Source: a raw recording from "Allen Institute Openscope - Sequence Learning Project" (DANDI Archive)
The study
Head-fixed mice on a running wheel passively watch three 2 s greyscale natural movie clips (A, B, C) while two-photon microscopy images four visual cortical areas at two depths each. Random-order sessions come before and after training on the fixed sequence A-B-C. The study asks whether cortical neurons come to predict a learned sequence, and whether this is common to several areas.

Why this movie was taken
It is one recording of many, not chosen for what it shows, from a random-order session with no earlier training on record. Awake female mouse 688426 (141 days; Cux2-CreERT2;Camk2a-tTA;Ai93), V1, 275 µm deep, 66 min into the session. GCaMP6f in upper-layer excitatory neurons brightens when a cell fires. Left: fluorescence. Right: dF/F against each pixel's median in this clip, 0 to +84%; flickering speckle is noise. 142 frames, 0 to 59.32 s, about 0.42 s apart, each averaging 4 raw frames, so fast events are blurred; smoothed and motion-corrected. Pixel 1.19 µm. Onsets (s): B 0.8, 6.8, 18.8, 26.8, 44.8; C 8.8, 16.8, 24.8, 36.8, 50.8; grey 10.8, 20.8, 22.8, 28.8-34.8, 40.8, 54.8, 58.8; A in the other 2 s slots. Running (cm/s, 3 s means): 9, 39, 6, 0, 2, then 0.

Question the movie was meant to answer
Which V1 cells change in fluorescence, when, and does this relate to clips, grey screen or running?

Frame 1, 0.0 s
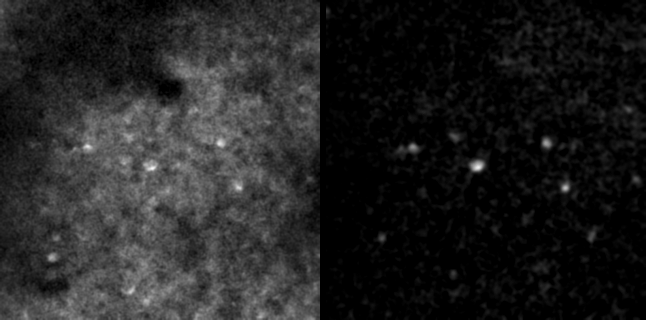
This is layer 2/3 of primary visual cortex in an awake mouse, a sheet of excitatory pyramidal neurons embedded in a dense mesh of dendrites and axons. Visual input reaches these cells largely through layer 4 and from neighbouring pyramidal cells, while local inhibition keeps most of them quiet. Feedback and neuromodulators, which vary with running and arousal, adjust their gain. When a cell fires, calcium enters through voltage-gated channels and binds GCaMP6f. The indicator brightens quickly and decays over several hundred milliseconds, so each frame reports recent spiking rather than single spikes. The experiment asks whether these cells follow particular clips, grey screen or locomotion. With the clips in random order and no training on record, this is a baseline for later sequence learning.

Activity is already sparse and spread out: one soma near the middle of the field is strongly above its own median, and about four others are moderately so, against diffuse neuropil with little coherent change. The dark, sharply bounded gaps are probably blood vessels, which lack indicator, and the dim corner may lie under a surface vessel. The mouse is moving at a modest pace, and the slot timing puts the end of an A clip here, but one frame cannot assign these responses to either.

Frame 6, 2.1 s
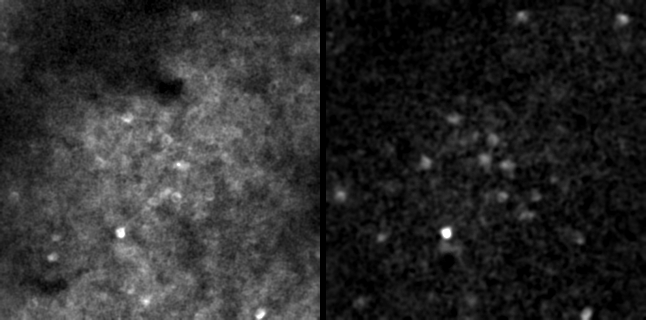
A largely new group of pyramidal cells fires together late in clip B, after the first group has fallen quiet. The strongest soma at the start dims within about 0.4 s and is near baseline by 0.8 s, as expected when spiking stops and GCaMP6f releases calcium. One neighbour stays bright until about 1.3 s, so it probably kept firing past B's onset at 0.8 s.

The onset itself recruits few cells. The larger response comes at 2.1 s, when about a dozen somata rise and one goes from a faint ring to the brightest in the field. Neuropil rises too, suggesting broader input to local dendrites and axons. A feature of the clip could drive this, but the mouse is also about to run much faster, so arousal could be raising gain; B's repeat at 6.8 s will help only partly if running differs.

One soma near the lower vessel stays bright without a matching dF/F signal, so its brightness probably reflects a high baseline.

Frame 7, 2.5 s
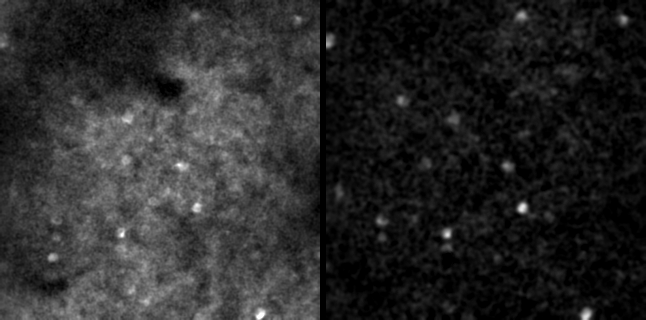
The population response in clip B is brief and changes membership within one frame. Of the roughly dozen somata that rose at 2.1 s, the cluster near the middle of the field has largely returned to baseline. The cell that was brightest has dimmed clearly but remains active. These falls fit short bursts that have ended, with GCaMP6f losing calcium over a few hundred milliseconds.

Other pyramidal cells have now fired: a soma just below the fading cluster becomes the brightest in dF/F, and others appear at the field's edge and in its upper part. A few cells, including those near the top and bottom borders, stay elevated, so they probably kept spiking.

Neuropil has also dimmed, so shared local input has probably eased. Such rapid handover suits cells tuned to successive movie features better than a steady arousal-driven gain increase, which would be expected to sustain or broaden activity. Still, 3 s running averages cannot exclude a brief movement-related burst.

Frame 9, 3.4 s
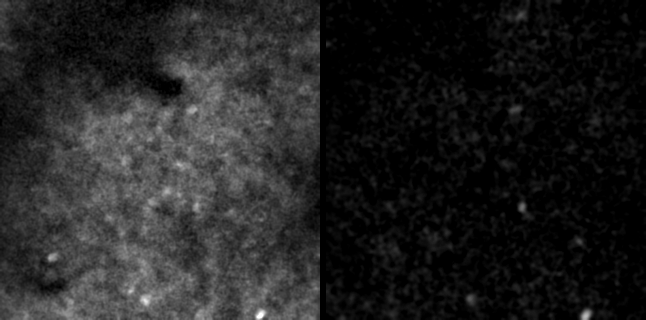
The late-B response ends as clip A takes over at 2.8 s, and A's first 0.6 s recruits few pyramidal cells in its place. The soma below the fading cluster peaks at 2.9 s and is much dimmer by 3.4 s, while most other active somata fall to baseline. Their spiking has probably stopped, leaving only decaying GCaMP6f signal. Two somata near that cluster brighten only at 2.9 s, around the clip change, too early to say which clip drove them. By 3.4 s only weak signals have appeared elsewhere, including one soma near the lower border. The cell at the bottom edge is the strongest left, but it rose in late B, peaked at 2.9 s and is already dimming. It fits a late-B burst whose calcium outlasts the switch, although a few spikes during A could prolong it.

Neuropil dF/F also falls, consistent with less shared input. Running averages 39 cm/s over 3–6 s, so if the mouse has already sped up, locomotion is not raising activity broadly here. A slight focus shift could contribute, although several somata remain sharp.

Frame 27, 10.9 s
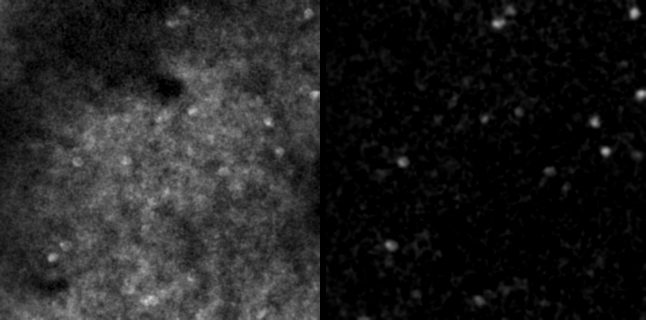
Two cells from the opening frames fire again as clip A plays, while other small groups take turns through B and C. An upper soma right of centre, which had stayed bright until 1.3 s, becomes strongly active from 4.2 s, late in the first A, joined by a neighbour below. In the second A the central soma that was brightest at 0.0 s fires again, peaking at 5.9 s, and the upper soma flares anew at 6.3 s. The opening frame was also late in an A clip, so these two cells probably prefer something in A. By 7.2 s, 0.4 s into B, only the upper one is clearly active, from persisting spikes or residual calcium.

Late in B (8.4 s) another soma and several near the lower border respond, and neuropil rises again, as in B's first showing. C then recruits mostly different cells: one near the lower border is intense at 9.3 s, then one at the field's edge, while the upper A cell returns weakly, so its selectivity is not absolute.

About ten cells are active at 10.9 s, only 0.1 s into grey and therefore probably reporting late C. Running averaged 39 cm/s over 3–6 s and 0 over 9–12 s, so this recruitment in a still mouse favours visual drive, without excluding slower arousal effects.

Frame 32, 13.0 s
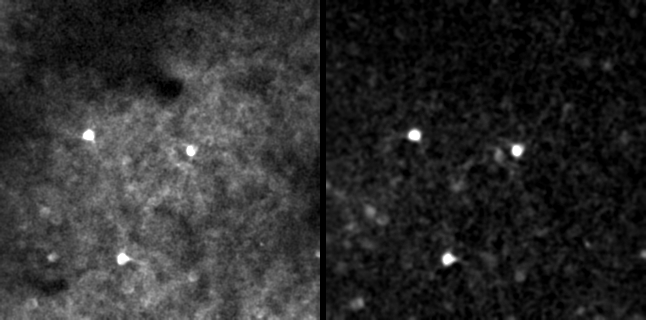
Grey quiets most late-C pyramidal cells, then clip A's arrival triggers a strong, synchronous but very sparse response. By 11.4 s most of the earlier group has faded, supporting its link to late C. Two cells behave differently: one left of centre brightens and stays active until 12.2 s, and one near the lower border peaks at 11.8 s. They probably spiked during grey, as an offset or luminance response or spontaneously.

At 13.0 s, 0.2 s after A's onset, three somata become intensely bright and neuropil rises as much as in the first late B, suggesting strong shared input. One was already faintly active at 12.6 s, so its rise may have begun before A. None of the three is among the cells that fired in the earlier A clips, so A's content alone does not explain the burst. A's onset at 2.8 s, straight after B, recruited few cells, so the grey-to-movie change may matter, perhaps with recovery from adaptation. Running averages 2 cm/s over 12–15 s after 0 over 9–12 s, so a brief movement could also have contributed.

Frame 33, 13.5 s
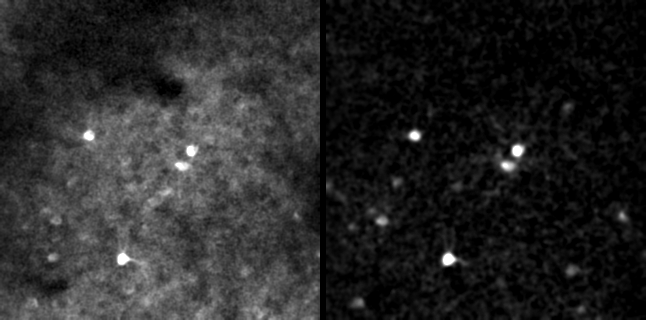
Clip A's response continues past its onset and gains new pyramidal cells, while the shared input appears to ease. At 13.5 s, 0.7 s into A, all three intense somata remain bright. The lower one now shows thin processes leaving its soma, probably proximal dendrites filling with calcium as repeated spikes back-propagate into them. The left one has shrunk slightly, so its firing has probably slowed or stopped; residual calcium could explain part of the persistence, and display saturation hides smaller changes.

A soma just beside the right-hand cell has newly become strongly active. In the lower-left pair, one cell fades while its ring-shaped neighbour brightens, and weaker cells appear toward the right edge. Neuropil dF/F falls, as after B's brief late response. A transient grey-to-movie drive followed by responses to A's changing content would fit, so onset alone probably does not explain the whole pattern. Neighbours changing in opposite directions argue against a uniform arousal effect.

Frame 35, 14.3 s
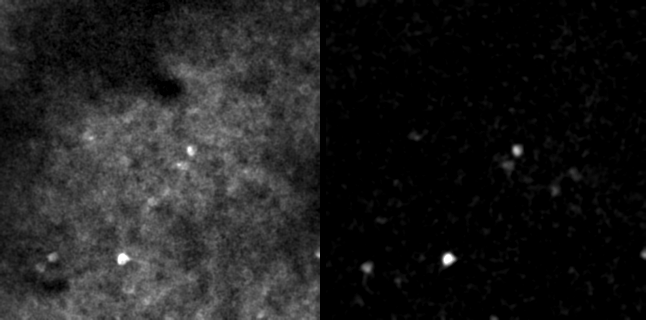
Clip A's onset response is now winding down cell by cell, with little new recruitment 1.5 s into the clip. The left soma dims sharply by 13.9 s and is close to baseline by 14.3 s. The right-hand pair lags: the lower cell, which joined at 13.5 s, is already fading at 13.9 s, while the upper stays intense until then and dims only by 14.3 s. These staggered declines fit bursts ending at different times, followed by GCaMP6f decay.

The lower soma remains intensely bright, 1.3 s after it first flared, so it probably keeps spiking. Its dendrites have faded, as expected if firing has slowed, because thin processes clear calcium faster than the soma. A cell at the right edge flashes at 13.9 s and soon weakens, while a soma beside the lower-left vessel brightens by 14.3 s with a faint process.

Neuropil dF/F drops further, suggesting less shared input, though a slight focus shift could contribute.

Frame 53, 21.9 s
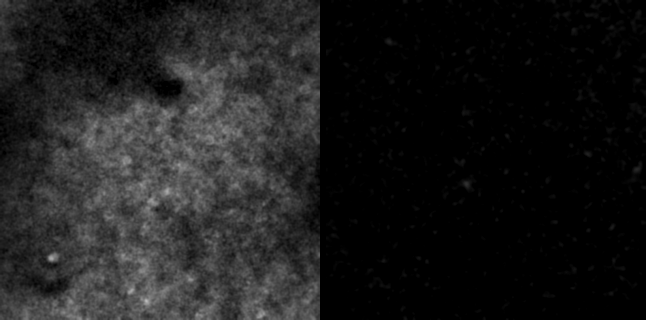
Movie clips keep small, changing groups of pyramidal cells firing on top of one unusually persistent cell, and grey then silences almost all of them. The intense lower soma dims to a low point at 15.1 s, early in the second A, is intense again from 16.0 s and stays so through C. It weakens from 19.4 s in B and fades to baseline by 21.9 s, 1.1 s into grey. Because calcium from one burst would have decayed, it must have kept spiking across all three clips. This weakens the earlier link to A specifically; a shared visual feature, strong recurrent excitation or a spontaneous active state could explain it.

The upper right-hand cell from A's burst is bright again at 15.6 s, weakens, then rebounds at 17.2 s, 0.4 s into C, before fading, so it is not A-specific either. Another right-hand soma flashes intensely at 16.0 s, late in the second A. Neuropil rises broadly at 16.8 s, too close to C's onset to assign, and different somata respond late in C and during B. With running averaging zero after 15 s, visual drive explains the changing groups better than locomotion, though arousal may vary in a still mouse.

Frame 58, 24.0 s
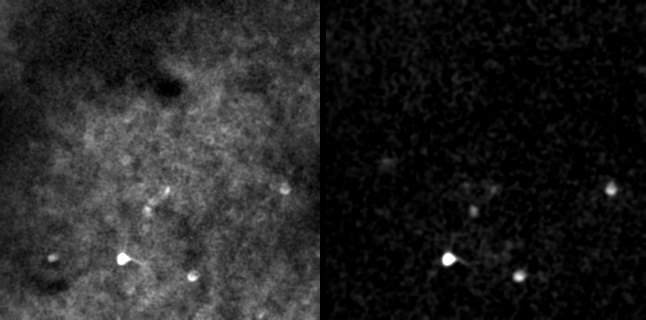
Pyramidal cells fire again without a movie, so grey does not simply hold this network silent. The screen stays grey from 20.8 to 24.8 s, and the layer is almost quiet until 22.7 s. By 23.1 s a lower soma becomes strongly active; it is the same cell that fired through the A, C and B clips before, so its active state has restarted without visual change. A central soma and one toward the right edge respond more weakly. The lower cell holds steady and strengthens by 24.0 s, when a process fills from its soma, as expected with strong spiking. The right-edge cell instead dims at 23.6 s and rebounds by 24.0 s, too fast a rise to be residual calcium, so it probably fired at least two bursts. A soma near the lower border and another just below the central one join, while neuropil rises only faintly.

With no running, this is probably spontaneous recurrent activity, though eye movements or arousal could contribute. The first responses follow the second grey slot by 0.3 s, but grey-to-grey should change nothing on screen. Clip-locked bursts elsewhere therefore need repeats before being called visual.

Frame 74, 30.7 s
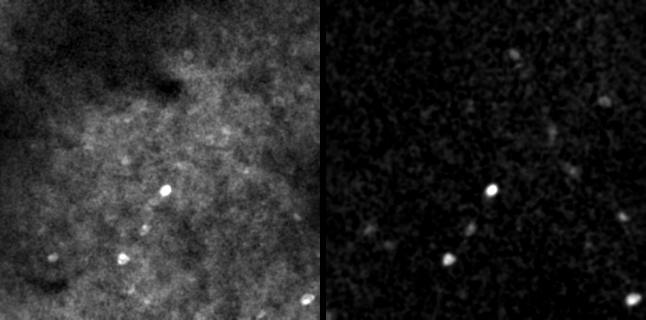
One pyramidal cell fires on regardless of the screen, while the clips recruit others only sparsely. The persistent lower soma stays intense through C, B and 1.5 s into the next grey, dimming slightly by 30.7 s. Spikes must have kept renewing its calcium, most likely through recurrent drive or an intrinsic active state.

C's arrival after grey leaves the other cells quiet at 25.2 s, so a grey-to-movie change alone does not explain A's strong response at 13.0 s. Late C then drives one upper-right cell to an intense, brief peak at 26.5 s. Late B again brings a broad but weak response at 28.2 s, 1.4 s into the clip: neuropil rises and about a dozen somata brighten faintly. The timing matches late B at 2.1 and 8.4 s, so a moment in this clip probably drives shared input. It is weaker than at 2.1 s, when the mouse was about to run, so running or arousal may have boosted that first response.

Grey nearly silences these others by 29.4 s. A central soma then flares by 30.3 s with another near the upper vessel, and one at the lower corner joins at 30.7 s. The central cell was also weakly active in the earlier grey and late B, so it is not clip-specific.

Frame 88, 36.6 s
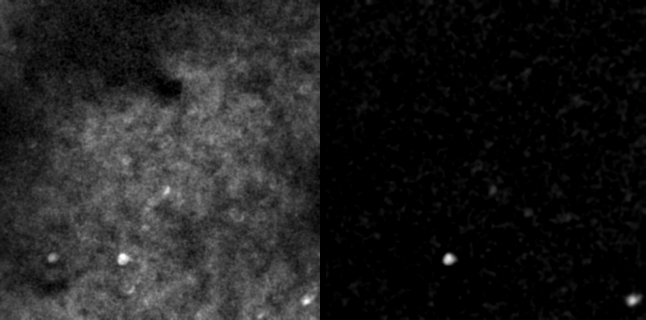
Layer 2/3 keeps producing spontaneous firing during 8 s of unbroken grey, then falls almost silent just before clip C. The persistent lower soma recovers by 31.6 s with a process filling from it, so its dip at 30.7 s was not the end of its active state. It stays intense until 36.2 s and dims at 36.6 s; renewed spiking must have sustained it without a movie or running.

Other pyramidal cells fire in overlapping turns. The central cell stays bright to 31.6 s, then fades; different somata to its upper right flare at 31.1, 31.6 and 32.8 s. The upper-right cell that peaked in late C at 26.5 s strengthens again until 33.7 s, and the central soma that led in early A clips fires weakly beside it, so neither needs its clip. The lower-corner cell fires in two episodes, near 31 and 35.3 s. Neuropil rises between 30.7 and 31.6 s, nearly as much as in the weaker late-B responses, so some of this firing probably rides on shared network input; the later one-by-one events, with less neuropil signal, fit local recurrent or intrinsic drive. Waning recruitment by 36.6 s could reflect falling arousal, though pupil data would be needed to test that.

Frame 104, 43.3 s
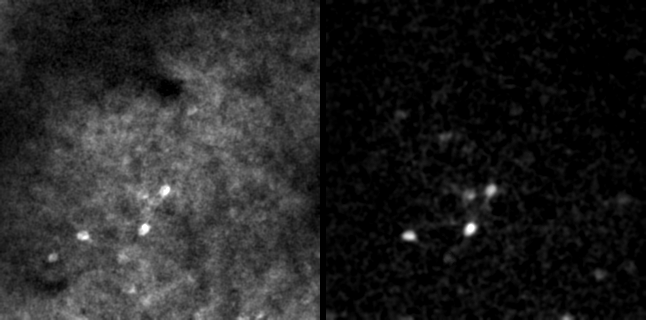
Clip A after grey again meets a sparse, near-synchronous burst, but in a different set of pyramidal cells. At 43.3 s, 0.5 s into A, three somata are strongly active with weaker ones beside them and at the bottom edge, after near silence at 42.1 s. None of them took part in the burst at 13.0 s. The right-hand one is the central cell that flared in grey at 30.3 s, so it does not need A. The timing after grey repeats, but the cells do not; the layer may recover excitability in grey and then respond through whichever cells are most excitable, or one of the bursts may be chance. A after C recruits almost nobody else at 40.0 s, and C after grey is again weak at 37.9 s. With the mouse still, movement is an unlikely cause.

Late C drives the upper-right cell, intense at 38.7 s and nearly gone by 40.0 s. It peaked at the same point of C at 26.5 s, though it also fired in grey, so its link to late C is suggestive. A cell at the top border flashes with it at 38.3 s. The persistent lower soma stays active through C and A, then halves about every 0.4 s from 40.8 s and reaches baseline by 42.1 s, as expected once spiking stops. Having earlier fired through 8 s of grey, its active state probably ended on its own.

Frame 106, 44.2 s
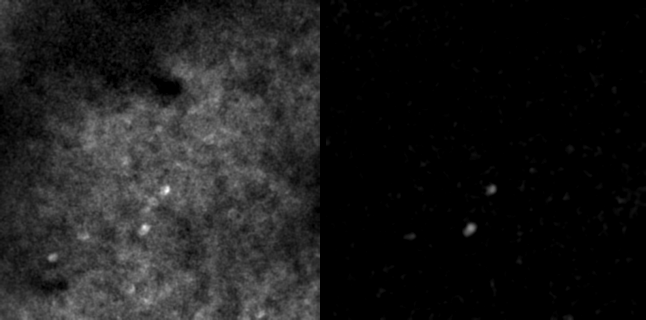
Clip A's burst after grey is already ending about 1.4 s into the clip, and no new pyramidal cells have joined, so the drive appears confined to the opening of the clip. The weak fourth soma is almost gone by 43.8 s and the left soma has dimmed. The lower and right-hand somata stay intense until then and fade clearly by 44.2 s, the lower one remaining strongest. These staggered falls suggest that each cell stopped spiking at its own time, with residual GCaMP6f calcium making up much of what remains.

The burst at A's earlier onset, in other cells, recruited a neighbour 0.7 s in and left one soma intense beyond 1.5 s. Only the rough timing after grey is shared, so this is not the repeated response of a fixed A-tuned group. Background dF/F also drops by 44.2 s, suggesting less shared input, although a slight focus shift could exaggerate this final dimming.

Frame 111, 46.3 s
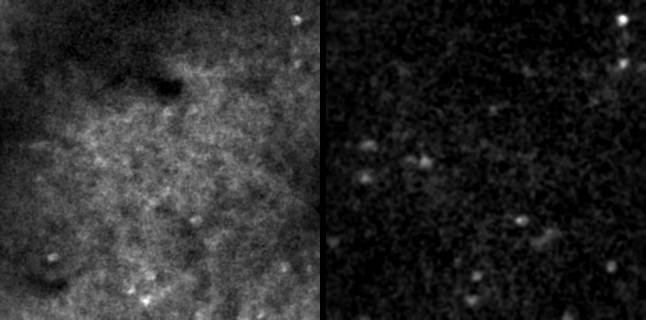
Late clip B again recruits a scattered group of pyramidal cells together, this time in a mouse that is not running. As A's burst fades, one new cell near the lower border rises at 44.6 s, late in A, peaks at 45.0 s across the switch and fades as two neighbours become active at 46.3 s. B's first second drives little else: a lower-right soma rises 0.2 s after onset and stays moderately active. At 46.3 s, 1.5 s into B, about nine somata are active, led by two in the upper-right corner, and neuropil signal rises about 5%.

Neuropil rose at the same point of B at 2.1, 8.4 and 28.2 s, though not clearly at 20.2 s, so a feature 1.3–1.6 s into the clip probably drives shared input to the layer, with running not needed. The cells vary more than the timing: the leading corner cell and a left-hand soma also fired at 2.1 s, but most others are new. Gain and recent activity in each cell, which differ between showings, probably decide which ones cross threshold.

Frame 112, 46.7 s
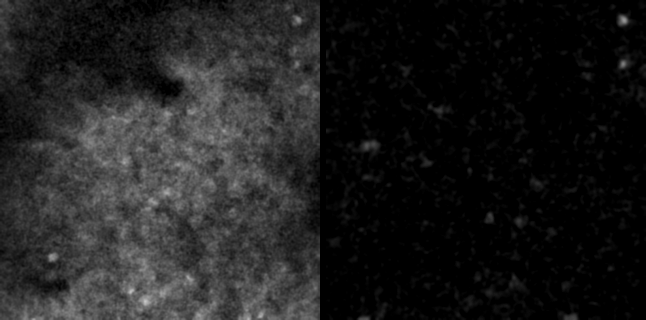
Late B's group response collapses within one frame, just before A takes over at 46.8 s, so A's arrival cannot be what ended it. Most of the roughly nine active somata fall close to baseline; the lower-right one leaves only a faint trace, and those near the lower border nearly vanish. The upper-right pair dims but stays the clearest, and a left-hand soma remains weakly active, so these probably spiked longest or simply hold residual calcium.

B's first showing also faded between 2.1 and 2.5 s, which fits brief drive from one moment of the clip. Then, however, other cells fired strongly in succession; here only a weak soma appears beside the fading lower-right one, so the later part repeats less well.

Neuropil dims across the whole field at the same time. A steadily bright soma beside the lower vessel keeps its brightness and the vessels stay in place, so a focus shift is unlikely to explain the drop. Shared input has probably eased, with GCaMP6f decay following it, and brief inhibition recruited by the burst could have helped end it.

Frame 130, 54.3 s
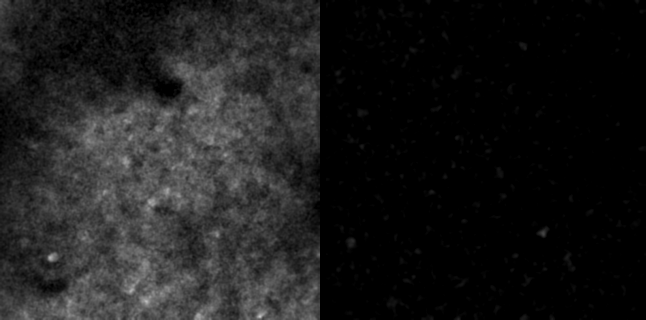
Layer 2/3 pyramidal cells respond weakly to back-to-back A clips, then more strongly around clip C. At 49.2 s, 0.4 s into the second A (onset 48.8 s), no intense burst like those seen when A followed grey appears, consistent with adaptation to preceding movie contrast. The left soma is an exception: weakly active in late B, it rises at 48.0 s, sags by 48.8 s, fires again to a peak at 49.2 s and is nearly gone by 50.5 s. A right-hand soma flares at 49.6 s, 0.8 s into A, and fades within a second.

C then recruits several somata at 51.7 s, led by an intense cell at the lower border that fades by 53.0 s, while one right-hand soma stays moderately active until 52.2 s. At 53.0 s a central cell flares with several weaker ones. It was already rising at 52.6 s, before A's onset at 52.8 s, so late C or spontaneous firing probably started it, as suggested for the ten cells at 10.9 s. None of the main cells match those of earlier late-C responses. The central cell dims at 53.4 s and rebounds weakly at 53.9 s, so it probably spiked again during A. By 54.3 s A leaves the layer almost silent. With no running, changing visual drive is the simplest reading, though spontaneous bursts remain possible.

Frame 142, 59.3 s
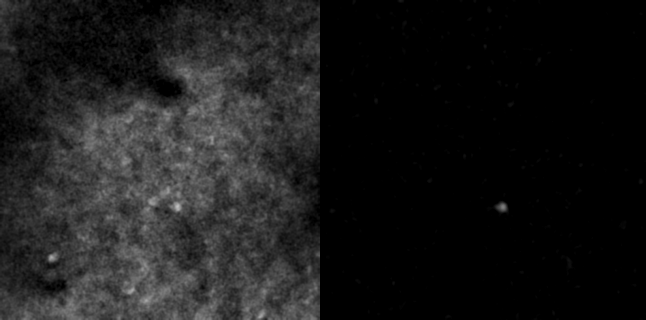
Grey now releases the most widespread activity of this stretch, and clip A then fails to trigger a burst. At 55.1 s, 0.3 s into grey, a central soma and two cells at the field's edges are active. By 56.0 s the central cell is intense and about eight weaker somata join above it. A partly different group is active at 56.8 s, too close to A's onset to be its response. With no running, a spontaneous network event, arousal or an eye movement could be responsible.

By 57.6 s, 0.8 s into A, the central cell has faded and only one lower-right soma responds clearly, with a few weak ones joining at 58.1 s. The two earlier post-grey bursts were strong at this stage but in different cells, and now there is none. A after grey therefore has no repeatable cell response here; state-dependent gain, perhaps reduced by the preceding activity, or coincidence would fit.

The central cell fires again by 58.9 s, within about 0.1 s of the switch to grey, and is already dimming, almost alone, at 59.3 s. It fired near the onset of both of the last two greys but at none of the four earlier movie-to-grey changes, so an offset preference is possible and chance is not excluded.

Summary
Layer 2/3 pyramidal cells in V1 spike sparsely, and each burst's calcium lights GCaMP6f before decaying, so frames report recent firing. Visual drive, local recurrence, inhibition and arousal probably determine which cells fire.

Small groups took turns throughout. Late B brought a brief rise of neuropil and scattered somata 1.3–1.6 s into the clip at 2.1, 8.4, 28.2 and 46.3 s, but not clearly at 20.2 s. Two cells active at 0.0 s fired again in A at 4.2–6.7 s. About ten cells were active as C gave way to grey (10.9 s). A after grey met sparse, intense bursts at 13.0 and 43.3 s, in different cells, and none after 56.8 s. Grey quieted many cells, yet firing arose during grey at 23.1–24.0, 30.3–35.8 and 55.1–56.0 s. One lower soma fired through movies and grey from 13.0 to about 21 s and again from 23.1 to 41 s. Fewer cells were active per frame after 15 s than before. At 58.9 s a central cell fired almost alone in grey.

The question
The movie answers partly. Changing cells and their times are clear. Late B is the best sign of clip-related drive: neuropil and the number of active cells peak at the same point in four of five showings, with or without running. The cells themselves mostly differ between showings, although a corner cell led or joined at both 2.1 and 46.3 s. One upper-right cell peaked late in C at 26.5 and 38.7 s but also in grey at 33.7 s. A after grey gives no repeatable cell response. Clear firing in grey means that some clip-timed activity may be spontaneous. Running is barely tested: there was one bout, and activity was sparse at 3.4 s but broader in a still mouse at 10.9 s. The higher activity of the first 15 s could reflect running, arousal or chance.

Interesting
1. One pyramidal cell fired for most of 28 s (13–41 s), across A, C, B and grey, with a silence of about 1.5 s near 22 s; no other cell here stayed strongly active beyond about 3 s. When it stopped, its signal halved about every 0.4 s, which argues against slow calcium handling in a damaged cell. Recurrent drive or intrinsic bursting could explain it. The epileptiform events known in some GCaMP6 lines, seen in 1 of 7 mice of this genotype (PMC5604087), are brief and widespread, so they fit poorly. I am confident of the persistence, not the cause. Longer recordings and cell-attached recording would help.

2. Late B's timing repeats better than its cells. A moment in the clip may send shared input each time, with recent activity, gain or gaze selecting who fires. Stochastic variation across trials is known in V1 natural-movie responses (PMC8397750). Confidence in the timing is moderate, with five showings; tens of repeats with eye tracking would show which cells are reliable.

3. Background signal dipped by about 3–6% within 0.6 s of five of six movie-to-grey changes (such as 29.4, 41.2 and 59.3 s), and at some other times. Neuropil may lose visual drive at the change, but the dim corner fell by a similar fraction or slightly less, so less stray screen light or another field-wide brightness change is also plausible. Confidence in the cause is low; a calcium-insensitive red reference and a laser-off recording during the screen sequence would separate these.

